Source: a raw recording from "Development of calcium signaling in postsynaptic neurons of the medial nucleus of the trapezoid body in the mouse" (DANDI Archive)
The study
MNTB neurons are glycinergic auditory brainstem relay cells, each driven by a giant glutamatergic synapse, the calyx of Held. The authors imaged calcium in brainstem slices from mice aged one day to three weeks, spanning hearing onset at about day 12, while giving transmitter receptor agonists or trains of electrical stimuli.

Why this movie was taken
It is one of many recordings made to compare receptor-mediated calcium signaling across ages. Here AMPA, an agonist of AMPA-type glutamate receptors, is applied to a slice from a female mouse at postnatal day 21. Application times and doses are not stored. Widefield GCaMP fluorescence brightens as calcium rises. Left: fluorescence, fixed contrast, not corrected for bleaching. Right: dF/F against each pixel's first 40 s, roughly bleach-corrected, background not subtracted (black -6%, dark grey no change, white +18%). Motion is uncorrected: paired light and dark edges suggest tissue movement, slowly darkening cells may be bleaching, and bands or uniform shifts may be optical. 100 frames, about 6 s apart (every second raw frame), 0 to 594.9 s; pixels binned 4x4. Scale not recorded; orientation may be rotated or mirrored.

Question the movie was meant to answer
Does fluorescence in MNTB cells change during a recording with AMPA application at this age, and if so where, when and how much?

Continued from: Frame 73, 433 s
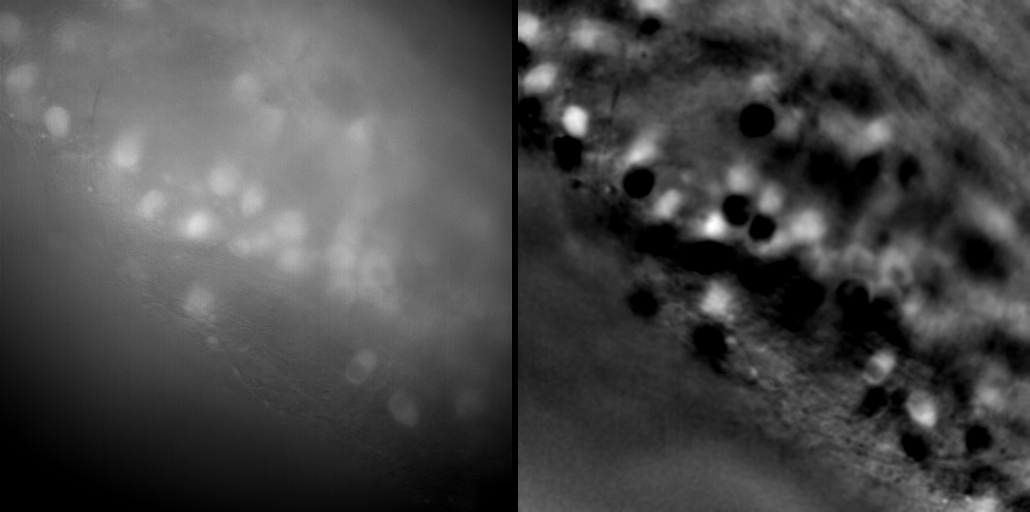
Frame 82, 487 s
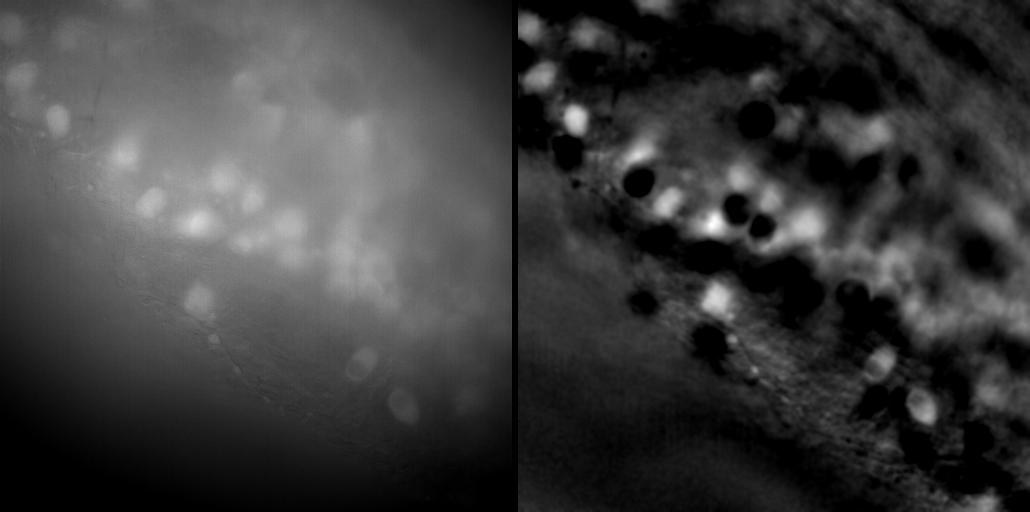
The MNTB neurons show no new AMPA response. From 433 to 481 s the somata keep nearly the same light and dark edges, including the compact brightest one, so neither a fresh calcium load nor its clearance is evident.

The one slow change lies along the fibre tract. The solitary soma there becomes slightly brighter and more compact, while small bead-like structures on a thin process beside it sharpen. A calcium rise could brighten the soma, but it would not sharpen its neighbours, so they are probably coming into focus together.

At 487 s the outer field, including cell-free tissue, darkens abruptly, while the soma-rich centre holds or lightens slightly. That pattern resembles a response confined to the nucleus, but the haze between cells brightens too and the change is a single step, so uneven illumination is likelier. A cellular signal would have to persist in individual cytoplasms once the background recovers.

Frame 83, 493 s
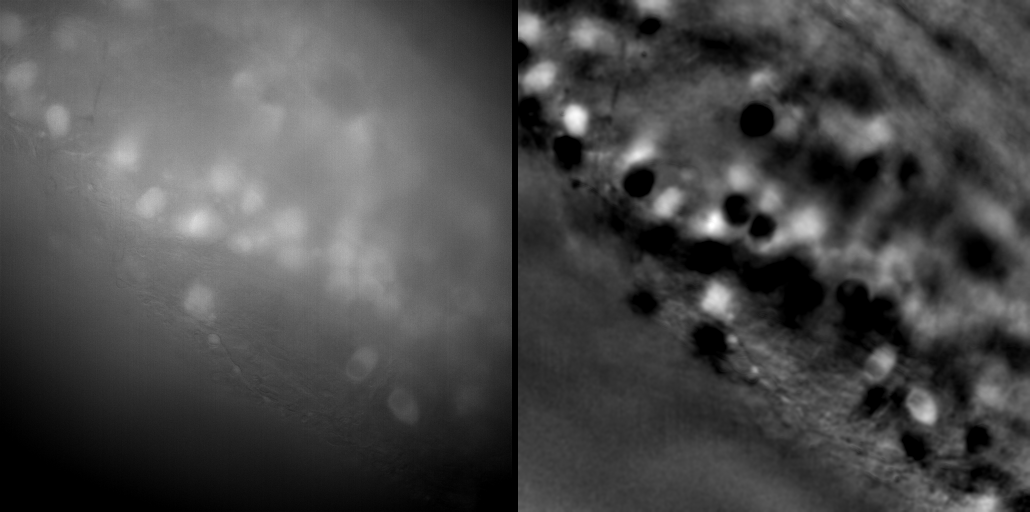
The MNTB neurons show no new calcium signal over these 6 s, and the response-like pattern at 487 s does not hold up. The outer field recovers, including the cell-free area beyond the fibre tract, while the compact brightest soma, its neighbours and the solitary fibre-tract soma stay almost unchanged. The contrast between the soma-rich centre and its surroundings therefore shrinks because the surroundings lighten, not because neurons clear calcium. This supports uneven illumination over a response confined to the nucleus.

The somata keep their paired edges, and the beads on the thin process remain sharp, so the slice has hardly moved in this step. No cytoplasm fills in on its own as it would with fresh calcium entry. Unlike the rise at 174 s, which stayed within particular cells and faded over minutes, this change belongs to the field and is gone within one frame.

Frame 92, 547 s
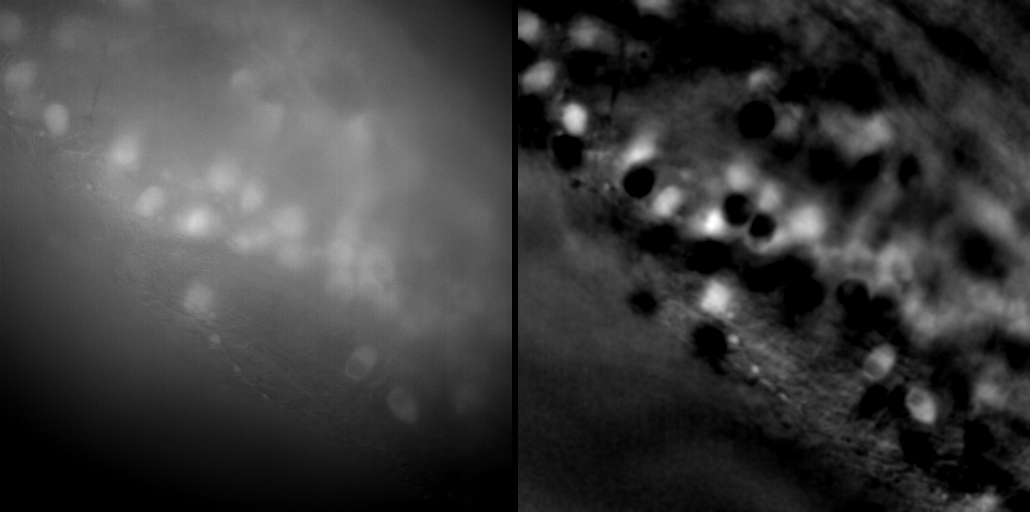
The MNTB neurons stay in the same state for another 54 s, with no sign of fresh calcium entry. From 493 to 541 s the compact brightest soma, its neighbours and the solitary fibre-tract soma keep almost the same brightness and paired edges, and the beads on the thin process stay sharp, so the tissue has largely settled in position and depth.

At 547 s the outer field darkens in one step, including cell-free tissue, while the soma-rich centre holds, much as at 487 s. The two elongated somata near the end of the group dim along with the fibres around them, so their dimming follows position in the field rather than calcium extrusion. This recurrence strengthens the case for uneven illumination.

With movement now small, a new transient like the one at 174 s should have been visible here. The cells that responded then are quiet again, as expected if AMPA has been removed or their receptors remain desensitized.

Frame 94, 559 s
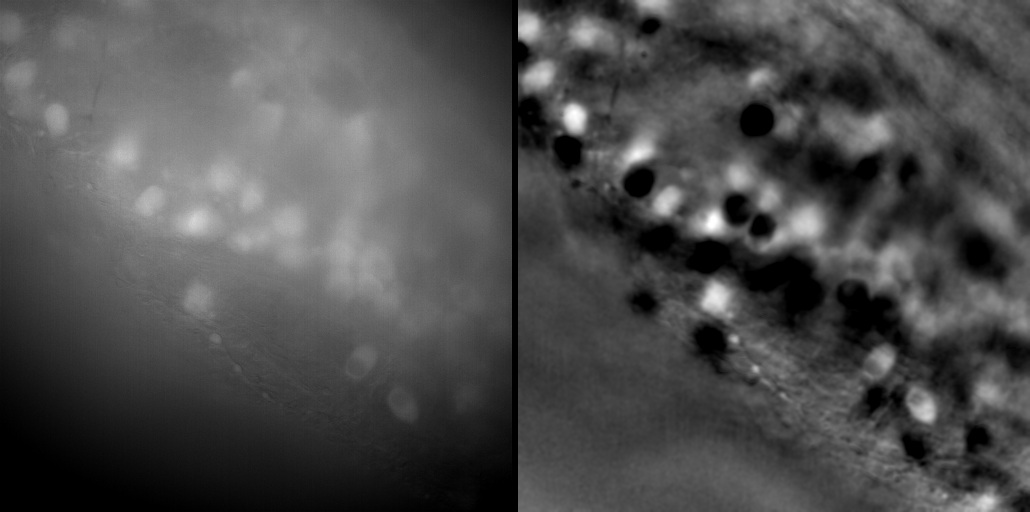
The MNTB neurons show no new calcium signal over these 12 s. The compact brightest soma, its neighbours and the solitary fibre-tract soma keep their brightness and paired edges. The beads on the thin process also stay sharp and in place, so the tissue has barely moved and a large cytoplasmic calcium rise should have been visible.

The outer field recovers, slightly by 553 s and mostly by 559 s, including the cell-free area beyond the fibres. The two elongated somata near the end of the group lighten with the tissue around them, which confirms that their dimming at 547 s followed illumination rather than calcium extrusion.

The somata therefore look steady late in the recording, probably with calcium entry and extrusion balanced near rest. A weak maintained entry cannot be excluded, because bleaching and the earlier focus changes leave no reliable zero level this long after the response at 174 s.

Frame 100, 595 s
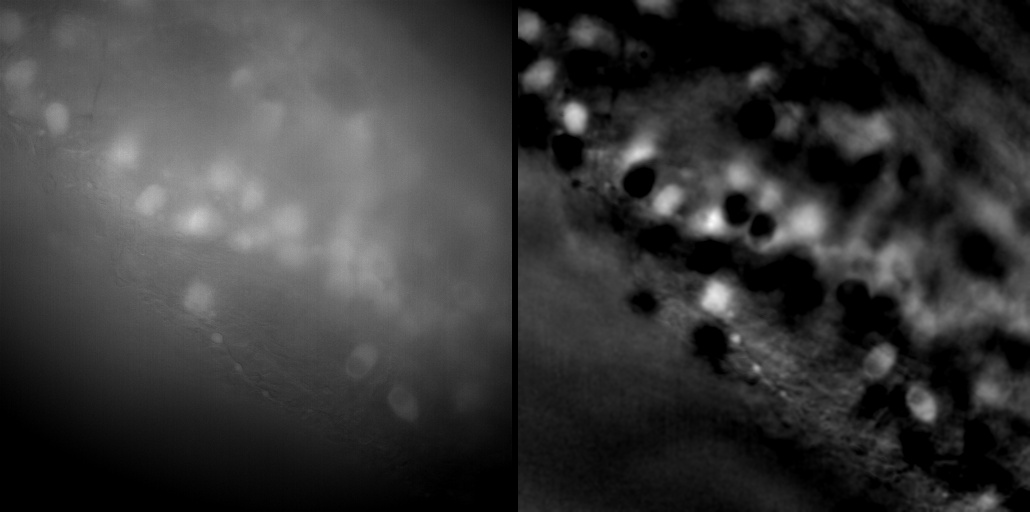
The MNTB neurons end the recording as they were at 559 s, with no calcium rise or clearance visible in any soma. The compact brightest soma, its neighbours and the solitary fibre-tract soma keep their brightness and paired edges, and the beads on the thin process stay sharp.

The outer field darkens mildly at 577 s, recovers, then darkens strongly at 595 s. Cell-free tissue dims too while the soma-rich centre nearly holds, so this is the uneven illumination seen at 487 and 547 s, not neurons losing calcium.

Over the whole recording, the P21 cells respond only in part. Three fibre-tract somata and the blurred tissue beside them gained calcium at 174 s and lost most of it over the next few minutes, while the main group showed no detectable rise. Mature potassium conductances and efficient clearance could keep the main group's response small, but uneven AMPA delivery would give the same picture, and without the application time or dose the two cannot be separated. The other lasting changes in the somata are mostly drift, focus and probably bleaching.

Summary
MNTB principal neurons normally fire when calyx glutamate opens their AMPA receptors. Calcium then enters, mainly through voltage-gated channels, and is buffered and extruded. Applied AMPA bypasses the calyx and tests these postsynaptic steps directly.

At 0 s about a dozen GCaMP-bearing somata lie among the fibres, several with dim, indicator-poor nuclei. The slice drifts throughout, quickly at first and slowly later, by rather more than one soma diameter in total, so each cell leaves a dark former position beside a light new one. Between 168 and 174 s, three somata along the fibre tract brighten in one step. From 180 s the blurred tissue beside them follows, up to the ring-shaped neurons at the end of the group. The nearest soma peaks at once and the other two at about 204 s; all then decline, the nearest almost fully by 330 s. The main group shows no rise. After about 373 s uneven movement in depth blurs the large round soma set apart from the group, while other cells and a beaded process sharpen. Steps at 487, 547 and 595 s include cell-free tissue, so they are optical. No second calcium response appears.

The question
Yes, but only in part of the field. Three fibre-tract somata and the haze beside them brighten from 174 s. Followed with the drift, the somata gain roughly 40 to 60% over the glow of their surroundings, or about 5 to 8% of total fluorescence with background included; the haze gains nearly 6%. By 252 s the somata keep about 30, 50 and 70% of their rises. The brightest soma, its ring-shaped neighbour and the large round soma stay within about 0.2% from 168 to 204 s.

Drift and focus do not explain this: the slice moved evenly and nearby fibres stayed equally sharp. In another P21 slice of this collection given AMPA, somata also brighten at 174 to 186 s, so AMPA is the likely cause. With application time and dose unrecorded, the silence of the main group could mean weak calcium entry at P21 or too little AMPA reaching it. Elsewhere, lasting changes at the somata are mainly drift, focus and probably bleaching.

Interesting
1. The response starts at one end and spreads over 6 to 18 s, yet stops near the ring-shaped neurons. AMPA may arrive from that side, or the fibre-tract cells may be a more responsive population. I favour uneven delivery, with moderate confidence. Applying AMPA with an inert dye from each side in turn, with and without an AMPA-receptor blocker, would test this.

2. A thin process beside the fibre tract shows beads at 487 and 595 s. They could be varicosities, or swellings caused by glutamate-receptor overactivation. Fainter, blurred spots lie along the same line earlier, and the beads emerged as the neighbouring soma sharpened, so they probably came into focus rather than formed. Z-stacks before and after AMPA would test this.

3. One compact soma is much brighter than its neighbours at 0 s, lacks an obvious dim nucleus and does not respond at 174 s. It could express more GCaMP, have higher resting calcium, or be unhealthy with indicator in its nucleus. The difference is clear, but its cause is not. Ratiometric calcium imaging, a viability dye and a nuclear stain would help.

